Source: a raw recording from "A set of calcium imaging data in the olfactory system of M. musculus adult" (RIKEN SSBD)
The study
Two-photon GCaMP imaging in living adult mice of sensory neurons, their axon terminals in olfactory bulb glomeruli, and mitral/tufted cells, comparing activity during nasal airflow (natural breathing, artificial sniffing or continuous flow) and during odors at several dilutions.

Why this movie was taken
It is one trial of many, in a tracheotomized mouse with GCaMP3 in mitral/tufted cells (probably dendrites in glomeruli, inferred). Odor: guaiacol 1:1000 (inferred from the file label), for 12 s; onset was not recorded and is estimated at about 55 s. Artificial sniffing, one cycle per 0.6 s (inferred); no sniff trace. Both panels show the same 497 x 24 µm strip. Top: fluorescence in gray. Bottom: dF/F against the mean of 48-53 s: black no change, red +30%, yellow +80%, white +150% or more, blue -25%, cyan -50%; blurred by 4 µm, detector offset not subtracted. Each frame averages 3 scans, 0.106 s apart, covering 48.0 to 75.9 s of an 81 s recording. No motion or bleaching correction. Not chosen for content; it may be uneventful.

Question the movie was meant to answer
Does fluorescence in this strip change around the odor period or with the sniff cycle, and if so where, when and in which direction?

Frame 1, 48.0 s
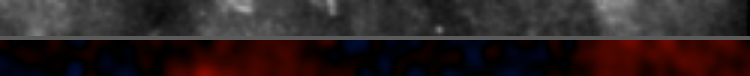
Mitral and tufted cells, the output neurons of the olfactory bulb, are expressing GCaMP3 here, and the diffuse fluorescence probably comes from their dendritic tufts in several neighbouring glomeruli, with dimmer tissue between them. From other work, each glomerulus collects axons from sensory neurons that share one odorant receptor. Glutamate from those axons depolarizes the tufts, calcium enters, and GCaMP3 brightens, while periglomerular and granule cell inhibition limits or suppresses the output. Sensory neurons are also mechanosensitive (PMC9354957), so airflow alone can pace some glomeruli. In this tracheotomized mouse the experimenter sets nasal airflow, and guaiacol, expected near 55 s, will test which tufts add an odor response to that background, or are inhibited.

Before the expected odor, the tufts are already unequally active: two broad territories, one left of the middle of the strip and one at its far end, sit about 7-8% above their own 48-53 s average, while the tissue between them stays near baseline with only weak, noise-like patches. Such regional elevation suggests higher calcium in particular glomeruli rather than a uniform brightness shift. It could be one phase of a sniff-locked rhythm, spontaneous bursting, or slight tissue motion; a single frame cannot separate these, and later frames should show whether it recurs every 0.6 s.

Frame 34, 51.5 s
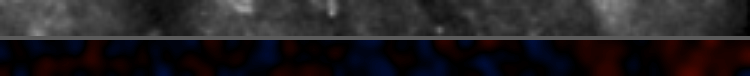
The tufts at the far end of the strip follow a steady 0.6 s rhythm, the period of the artificial sniff, well before odor is expected. In each cycle their calcium signal rises to about 6-12% above their average and falls to 8-13% below it, and cycle after cycle passes with almost no change in mean level. Without a sniff trace the link to airflow is inferred from the period, but sensory axons driven by airflow are the likely source. Landmarks shift by less than 0.2 µm with the rhythm, and the territory next to it swings by only about 2%, so tissue motion is an unlikely cause.

The tufts left of the middle carry the same rhythm more weakly, about 8% from trough to peak and nearly in phase, so they probably receive a smaller airflow drive. Tissue just past the middle behaves differently: it rises 5-7% for about half a second near 48.8 s and more briefly near 49.8 s, with no regular timing. That is probably spontaneous activity of another glomerulus, since the whole territory brightens together while its neighbour toward the far end stays flat.

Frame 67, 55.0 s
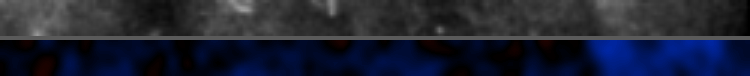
The far-end tufts keep cycling with the sniff period and show no early odor response. Calcium rises to about 7-10% above average and falls to 9-14% below it in each 0.6 s cycle, while the cycle mean stays within about 3% of baseline, so no excitation is being lost and no lasting inhibition is building. The low at 55.0 s is an ordinary trough. The swing stops at the same boundary in every cycle, suggesting one glomerular territory with its own airflow-sensitive input.

The tufts left of the middle continue their weaker, nearly synchronous rhythm of about 4% either way. Tissue just past the middle drifts down to about 7-9% below average at 54.2-54.5 s and is back slightly above it by 54.8 s. This is slower than a sniff and probably belongs to its irregular spontaneous activity, perhaps a pause in firing. The territory between the middle and the far end stays within about 2% of baseline. No tuft shows a clear excitatory response.

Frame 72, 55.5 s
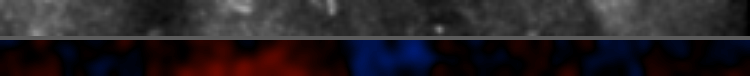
The far-end tufts run through one more ordinary cycle of their airflow rhythm, with no sign of odor. From the 55.0 s trough, about 12% below average, they reach baseline at 55.1 s and about 8% above it at 55.2 s, then fall to 5% below by 55.4 s. GCaMP3 in cortical neurons loses half its signal in about 0.19 s (PMC3465963), so it can follow a fall of this speed without any depth shift.

The tufts left of the middle rise a few percent with the far end at 55.2-55.3 s, fade, and then rise again to about 7% at 55.5 s. Their own rhythm should be near its trough at that moment, so this rise is out of step and could be the first trace of odor input. Their neighbours just past the middle fall about 8% below average from 55.4 s. That resembles their irregular dip a second earlier, so it is probably spontaneous; lateral inhibition is possible but not shown.

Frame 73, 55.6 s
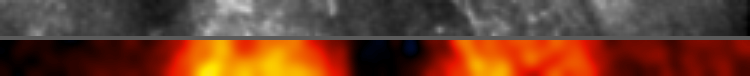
Mitral and tufted cells in two separate territories take up calcium abruptly, the first strong excitation in this trial and probably the start of the guaiacol response. Within about 0.1 s, the tufts left of the middle climb from about 7% to 60% above average, and those between the middle and the far end go from baseline to about 45%. Each territory spans about 90 µm, close to the median mouse glomerulus of 78 µm (PMC12686850), so two sets of receptor-matched axons probably release glutamate almost together. The left tufts lead slightly, so their 55.5 s rise was probably this onset. In three repeats of the trial the same two territories fire first, with the same small lead and at nearly the same point of the far-end rhythm, as expected if one inhalation delivers the odor.

The tissue between them returns to near baseline, giving no sign of deepening lateral inhibition, though stray light from active neighbours could hide a dip. The far-end tufts reach about 13% when their rhythm should still be low, so they too gain calcium or collect diffuse light from the active neighbours. Landmarks hold still, so sideways motion is unlikely.

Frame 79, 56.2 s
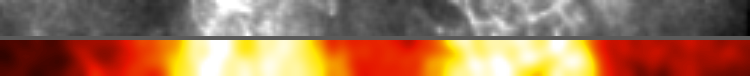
The two excited glomerular territories finish their first strong response and begin a second about one sniff later, the first direct sign that the probable guaiacol response is sniff-paced. Their tufts reach roughly 120-150% by 55.8 s, sag to about 90-100% by 56.0-56.1 s, then rebound by 56.2 s, 0.6 s after the first steep rise. The shallow trough probably reflects GCaMP3's slow decay plus continuing depolarization, so calcium from one inhalation carries into the next. In the territory toward the far end, thin branching processes brighten in place, as expected for dendrites filling with calcium rather than tissue shifting.

The tissue between them joins later, climbing from baseline to about 35% by 56.0 s and holding there while its neighbours sag. Stray light alone should have sagged too, so weaker, delayed excitation is likely; no inhibition shows. The far-end tufts now cycle between about 13 and 24%, so even their troughs lie above their pre-odor peaks. Either they receive some odor-driven excitation on top of the airflow rhythm, or diffuse light from the active tissue lifts their whole signal.

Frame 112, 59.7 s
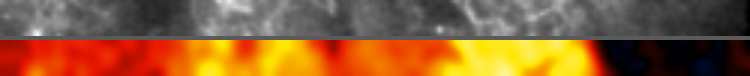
The probable guaiacol response continues as one calcium volley per sniff, and it weakens only a little. In the two strongly excited territories the signal swings by about 50% in every 0.6 s cycle: the tufts left of the middle between about 70% and 120-130%, those toward the far end between about 90% and at least 140%. Averaged over whole cycles, the left tufts fall from about 110% to 94%, mostly in the first second, and the others hardly at all. Sensory neuron adaptation, synaptic depression or GABA feedback onto axon terminals could trim the response.

The middle tissue builds more slowly, to about 60% at 57.8 s, then settles near 40%; its peaks trail its neighbours' by about 0.2 s, so it has an excitation of its own rather than stray light. Tufts at the opposite end stay near 15-17% until about 58 s and then climb to about 30%, while a compact bright structure there, perhaps a dendrite or small cell body, brightens in place to about 43%. Weaker receptor binding or spreading network excitation could delay this.

The far-end tufts keep their rhythm at about 16% trough to peak while their mean drops from about 19% to 7%. Fading excitation or growing inhibition could lower it.

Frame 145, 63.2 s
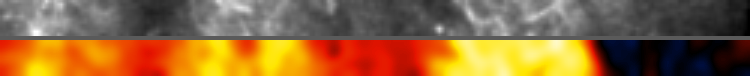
The two strongly excited glomeruli keep answering every sniff, while slower changes continue around them. Tufts toward the far end swing between about 85-90% and 135%, those left of the middle between about 62% and 114%, and their cycle means fall only about 6-7% over six sniffs. Continued receptor drive evidently persists; complete desensitization is unlikely.

Tufts at the opposite end keep gaining calcium, their mean rising from about 29% to 55% and their compact bright structure reaching about 73%. As they are recruited they begin to follow the sniff too, but about 0.28 s after the strong glomeruli, so they peak while those are near their troughs. Stray light cannot produce such reversed timing. In other work each mitral or tufted cell has its own preferred phase of the breathing cycle (PMC5179112); a later sensory input, or inhibition during the neighbours' volley, could set this one.

The middle tissue loses calcium, its mean sliding from about 42% to 28%. Local adaptation or growing periglomerular inhibition could explain the fall, but neither is shown. The far-end tufts still cycle by about 16%, around a mean near 5%, so they are neither silenced nor held below baseline.

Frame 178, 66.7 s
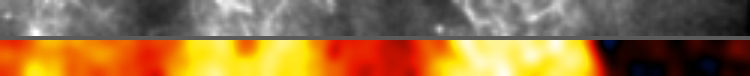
Mitral and tufted cells keep the probable guaiacol response going as a steady train of sniff-locked volleys. The two strongly excited territories move together, the tufts toward the far end between about 80% and 130%, those left of the middle between about 55% and 105%. Their cycle means decline only from about 112% to 102% and from 87% to 82%, so adaptation is slow and partial.

The opposite-end tufts now oscillate clearly in the reverse phase, by about 13% around a mean of 53-61%, peaking close to half a sniff after the strong glomeruli. The odor is thus represented by groups of output neurons active at different times within each sniff. The middle tissue, near 28-34%, swings by only about 6% and also peaks late, by roughly 0.27 s; the swing is weak here, but the same lag appears in repeats of the trial. Delayed sensory input or rhythmic inhibition from neighbours could cause either delay.

The far-end tufts keep cycling by about 16%, less than before odor, and their mean eases from about 5% to 1%. Their airflow response is reduced but not abolished, which fits mild inhibition, adaptation or weaker sensory input.

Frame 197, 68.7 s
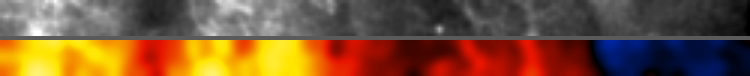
The mitral and tufted cells probably lose their guaiacol drive here: the strong response collapses about 12 s, or twenty sniffs, after it began, as expected if the odor ended. The last full volley peaks near 67.2 s, at about 124% toward the far end and 103% left of the middle. Tufts toward the far end then fall to about 40% by 68.1 s and 25% by 68.6 s, as glutamate release wanes and calcium is cleared. The middle tissue holds near 40% until 67.6 s and then drops to about 12-15%.

Other glomeruli do not simply switch off. Tufts left of the middle drop to about 34% at 68.0 s, then rebound to about 76% without the large sniff swings, while opposite-end tufts rise from about 60% to nearly 80%. The same dip and rebound occurs in three repeats, so it is a reliable offset response. Release from inhibition or input from residual odor could explain it; some mitral and tufted cells elsewhere respond to falling odor concentration (PMC6397952).

The far-end tufts swing between about 9% below and 8% above average until 67.5 s, then reach 15% at 67.8 s and 20% at 68.5 s while still dipping below baseline. Their airflow rhythm never stopped and now grows, which fits relief from inhibition or recovery of the sensory input.

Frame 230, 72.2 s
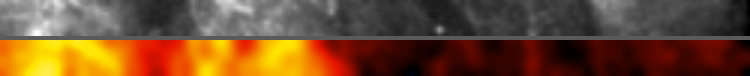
Mitral and tufted cells in two glomerular territories keep their calcium high for more than 3 s after the probable end of the odor, while their neighbours finish recovering. Opposite-end tufts hold near 80% and ease to about 73% by 72.2 s; those left of the middle top out near 80-85% and decline to about 62%. The middle tissue falls to a few percent by 69.3 s, and tufts toward the far end decline from about 25% to 10%. Since the same indicator clears quickly there, slow GCaMP3 decay alone cannot explain the persistence; calcium is probably still entering. Receptors sensitive enough to respond to residual guaiacol are one explanation, and self-sustaining tuft excitation another.

The left tufts also regain a small sniff rhythm, about 12%, but with changed timing: during odor they peaked with the far-end tufts, and now they peak about 0.3 s after them. A simple remnant of the odor volleys should have kept its phase, so a different balance of late excitation and inhibition probably drives them.

The far-end tufts cycle more strongly than before odor, by about 30% instead of 21%, with peaks of 22-30% and a mean of 11-14%. Rebound from inhibition or a sensitized airflow input could enlarge the rhythm.

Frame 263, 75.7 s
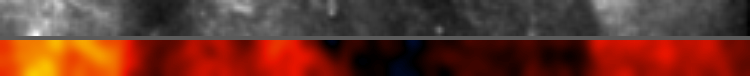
Mitral and tufted cells in the two persistent glomeruli lose calcium at different rates, so the long tail is ending glomerulus by glomerulus. Averaged over whole sniffs, the tufts left of the middle decline from about 62% to 32%, with swings of about 16% on the way, so 24% at 75.7 s is a trough. Opposite-end tufts, which were recruited most slowly, ease from about 73% to just under 60%. This gradual fall is far slower than the collapse seen earlier toward the far end, so it probably follows weakening input, as residual guaiacol clearing from the nose would produce. The left tufts still follow the sniff, which favours continuing rhythmic input over purely self-sustained excitation. Differences in receptor sensitivity could stagger the decay.

The far-end tufts hold their enlarged rhythm throughout, rising to about 25-31% and returning to near baseline in every cycle, about 30% from trough to peak. The airflow response therefore remains stronger than before odor, when its peaks reached only about 10%. The middle tissue stays within a few percent of baseline apart from small brief rises, resembling its pre-odor spontaneous activity.

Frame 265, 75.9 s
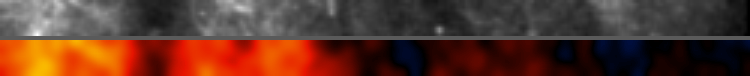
The far-end tufts pass through the falling half of another cycle, dropping from about 23% to 10% and then to baseline within 0.2 s. This is part of their enlarged post-odor rhythm of about 30%, so airflow still drives them more strongly than before odor. The indicator can decay this fast, and landmarks do not move with the sniff, so a depth shift is not needed to explain the fall.

Tufts left of the middle move the opposite way, regaining calcium from about 24% to 37%. Opposite changes rule out a uniform brightness shift and fit the late phase these tufts have kept since the odor ended, about 0.3 s behind the far end. Weak residual guaiacol may drive one and airflow the other; reciprocal inhibition is possible.

Opposite-end tufts hold near 55%, so the probable odor tail is unfinished about 8 s after the collapse elsewhere.

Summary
Mitral and tufted cells collect receptor-specific glutamate input in glomeruli; their calcium, read by GCaMP3, reflects that drive minus local inhibition. Before odor, the far-end tufts cycle every 0.6 s by about 21% from trough to peak, and the tufts left of the middle by about 8%, probably with airflow. At 55.6 s, two territories about 90 µm wide, left of the middle and toward the far end, fill abruptly with calcium, reaching about 130% and at least 140%, and then swing by about 50% in every sniff for 12 s, weakening only slowly. The tissue between them joins more weakly and later, and opposite-end tufts are recruited over about ten seconds, following the sniff in nearly the reverse phase. The far-end tufts gain a brief mean rise of about 19% that fades to near zero, while their rhythm shrinks to about 16%. After 67.5 s the strongest territory collapses to about 25% by 68.6 s. The left tufts dip to 34% and rebound to about 80%, and the opposite-end tufts peak near 85%; by 75.9 s they still hold about 37% and 54%. The far-end rhythm grows to about 30%.

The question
The movie answers both parts fairly clearly. Around the odor, fluorescence rises strongly in most of the strip from 55.6 s and falls 12 s later in some territories only. Three repeats of the same odor trial show the same pattern, but guaiacol as the cause remains an inference, because onset was unrecorded and there is no blank. Sustained inhibition of the far-end tufts is not shown.

With the sniff, fluorescence changes at 0.60 s throughout: in the far-end tufts all the time, in the two strong territories during odor, and in the left tufts weakly before and after it. Sideways motion with the sniff is below 0.2 µm and neighbouring territories differ in size and phase of the swing, so motion is an unlikely cause. Without a sniff trace, the phase relative to inhalation is unknown.

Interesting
First, neighbouring glomeruli end their responses differently: one collapses near 68 s, while the left tufts dip, rebound and persist, with their sniff phase shifted by nearly half a cycle. Residual guaiacol on sensitive receptors, release from inhibition or self-sustained excitation could do this. I am confident of the difference, which repeats, but not of the cause. Varying concentration, monitoring odor with a photoionization detector, and imaging sensory axon terminals would separate these.

Second, the far-end tufts' airflow rhythm is reduced by about a quarter during odor but never lost, then exceeds its pre-odor size by about 40%. Lateral inhibition with rebound, or adaptation and sensitization of the sensory input, could explain it. Confidence in the change is high, in the mechanism low. Blank trials and local GABA receptor block would help.

Third, opposite-end tufts peak about 0.28 s after the strong glomeruli, nearly half a sniff, and the middle tissue probably lags too. This suggests that glomeruli answer one odor at different sniff phases. Confidence is good for the opposite end and low to moderate for the middle, where the swing is small. Changing the sniff period would show whether the lag is a fixed time, as for slow input, or a fixed phase.

